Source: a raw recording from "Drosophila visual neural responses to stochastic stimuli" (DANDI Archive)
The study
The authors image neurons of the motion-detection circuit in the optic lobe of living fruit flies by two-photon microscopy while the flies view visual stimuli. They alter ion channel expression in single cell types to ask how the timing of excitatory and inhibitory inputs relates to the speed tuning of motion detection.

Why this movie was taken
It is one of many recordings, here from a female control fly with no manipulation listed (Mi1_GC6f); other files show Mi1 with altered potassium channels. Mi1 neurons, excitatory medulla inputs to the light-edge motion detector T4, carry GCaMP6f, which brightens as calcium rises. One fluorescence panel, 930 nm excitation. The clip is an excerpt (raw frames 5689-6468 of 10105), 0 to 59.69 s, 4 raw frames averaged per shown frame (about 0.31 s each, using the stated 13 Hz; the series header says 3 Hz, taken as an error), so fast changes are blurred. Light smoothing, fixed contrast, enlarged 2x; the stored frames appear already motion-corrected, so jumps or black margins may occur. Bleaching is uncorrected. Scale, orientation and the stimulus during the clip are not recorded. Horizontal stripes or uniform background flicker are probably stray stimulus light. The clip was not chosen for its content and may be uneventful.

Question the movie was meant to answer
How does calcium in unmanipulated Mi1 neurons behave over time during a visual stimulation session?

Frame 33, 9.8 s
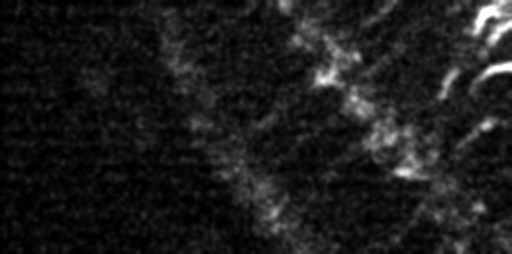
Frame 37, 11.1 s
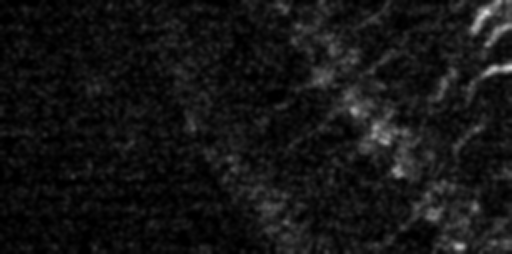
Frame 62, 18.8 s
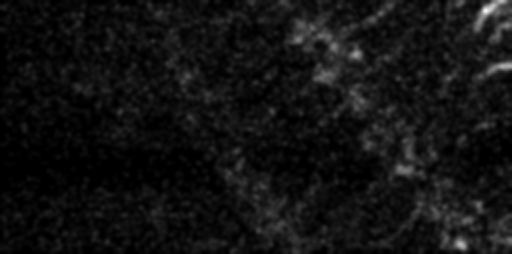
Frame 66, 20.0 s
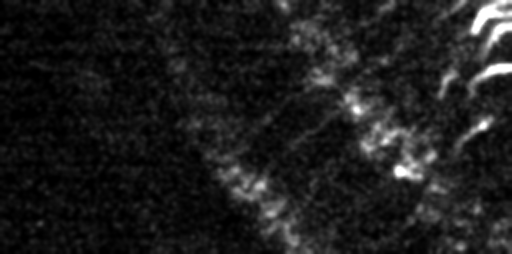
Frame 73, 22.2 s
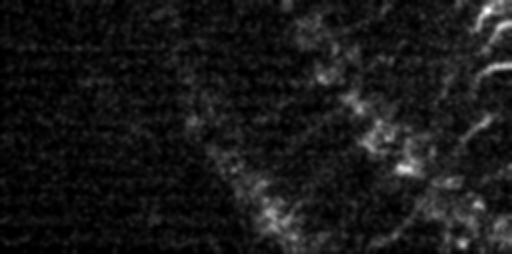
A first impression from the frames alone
One group of columns answers 2 to 3 s late after four separate onsets. Seen: these arbors gain little at the 9.8, 20.0, 29.8 and 49.8 s onsets, then rise while mid-band fades (about 12.3 to 12.9, 20.9 to 21.8, 31.1 to 32.3 and 52.3 to 52.6 s). Their own neurite brightens with them, clearest at 52.6 s. The delay is far longer than the lag between light and calcium in the fluctuating blocks, so slow GCaMP6f kinetics cannot explain it. Inference: a slowly moving or sequential stimulus reaches these columns later, or late release from surround inhibition excites them. The delay varies (about 1 to 3 s), which would suit blocks with different speeds or directions.

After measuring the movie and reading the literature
Some Mi1 arbors brighten late in steady blocks
In one control fly, a cluster of Mi1 nerve-cell arbors became brighter two to three seconds into three of six blocks of probably steady light, while neighbouring arbors were already fading; the cause is unknown.

Four decisive tests could not be run: there is no stimulus log, red marker, behaviour trace or receptive-field map. The cause of what follows is therefore untested.

Mi1 neurons carry light-increment signals to the fly's motion detectors. The first reader saw one group of arbors answer seconds after the rest at four onsets and suggested a moving stimulus. The late rise is visible, but in 3 of 6 blocks. At 9.4, 29.5 and 49.6 s the lower-right arbors and their neurite peak 2.7-3.2 s after onset, while the upper and middle band peak by 1.1 s. At 19.5 s they already rise early, at 39.6 s nothing responds, and the block cut by the clip's start shows early and not late signal. Six of eight bright spots in the group show the pattern in three blocks, and none of fourteen elsewhere in the band.

Several results weaken it. The group alone ranks 6 of 33 phases for locking to the onset. Its weak early response is a stronger difference than its late rise, and one bright spot fails a regression fitted in flicker. Search counts vary from 0 to 11 patches with threshold, and the eagDN movie yields 4 to 16, partly from a ramp. The same place and time course was found in none of five other movies.

Slow kinetics are excluded, because these arbors follow flicker without extra delay. Lateral shift is unlikely, since the null block shows the same shift without a rise; axial tilt remains possible.

The stimulus is probably a steady grey interleave. A line near 180 Hz dominates half of each 10 s cycle, when stray light is nearly constant, and Mi1 in another control is flat then. Onset responses follow prior darkness in two flies (0.90 and 0.89), but not in a third (0.30), and in this fly not significantly without the null block (0.80, p = 0.20). In two flies Mi1 is more active and patchier in these halves than in flicker, which grey alone does not explain. A constant-mean grating is not excluded.

Processing: averaging four raw frames blurs about 0.3 s and cannot create a 2-3 s delay. Smoothing and haze can spread early signal into this group, which would hide a delay and not create one. The excerpt limits the sample to six onsets, one of them cut. Motion correction before storage cannot remove tilt.

The nearest opened paper, PMC13211874, reports a transient then plateau in Mi1, averaged over cells. What is left as new is a regional late rise in one fly. The source paper could not be opened.

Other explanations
1. Sequential or slow stimulus, about 10%. For: D follows A/C in three blocks; patchy activity in steady halves in two flies. Against: a boundary and not a gradient of latencies, 3 of 6 blocks only, the steady-light evidence.

2. Spontaneous, state or eye-movement events, about 45%. For: present in half the blocks, patchy, patch position differs in a second fly; small simultaneous bumps in A at 12.6 and 32.3 s. Against: no behaviour recorded, so untested.

3. Slow release from surround or network suppression, about 25%. For: D is prompt in flicker and weak early in steady blocks. Against: no measurement tests it, and D alone is not clearly locked to the onset.

4. Slow indicator or slow cells: rejected. In flicker D correlates best with stray light at 0 lag (0.55), C at 0.3 s (0.54); D and C covary at zero lag (0.65). The one-frame D lead may be line-scan order.

5. Image motion or tilt, about 10%. Against: D versus shift r = 0.07 and -0.17; the null block has the same late y shift (+0.60) as responding ones (0.23-0.80) without a rise. For: y shift is late-positive in 5 of 6 blocks, and local structure changes slightly (D 0.86 to 0.94, C 0.91 to 0.82 at 9.4 s). No red marker, so axial tilt stays open.

6. Haze: an empty region beside D shows C's time course, so D's weak early signal may be partly haze.

7. Chance: 6 of 33 phases for D alone, about 10%.

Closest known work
PMC13211874 (opened), nearest: Mi1 GCaMP6f to 5 s full-field flashes shows a transient ON peak, then a sustained plateau. Same: cell type, indicator, uniform step. Differs: averaged over cells, ON/OFF flashes not flicker to grey. Left as new: only a regional late rise in 3 of 6 blocks of one fly.

PMC8371135 (opened): full-field flashes and noise in T5 inputs Tm9 and Tm4. Same: method. Differs: OFF-pathway cells; no late regional group in the passages read.

PMC7485980 (opened): Mi1-like cells labelled by a serotonin receptor line in 6 of 13 brains. Same: possible route for state modulation. Differs: no such timing in the passages read.

PMC9474608 (source): not openable.

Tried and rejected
Slow indicator kinetics, lateral shift and stray-light flashes as causes. A travelling wave: kymographs show patches with a boundary. A median stripe threshold gave broken block edges; replaced by a periodic fit. The 'empty' control region was contaminated by haze. The late-patch search as proof of uniqueness was rejected after eagDN matched it. D3 as independent support was rejected after the flicker-fitted regression. Searches on state modulation and spontaneous waves found nothing relevant; the limit was reached before eye-movement literature could be searched.

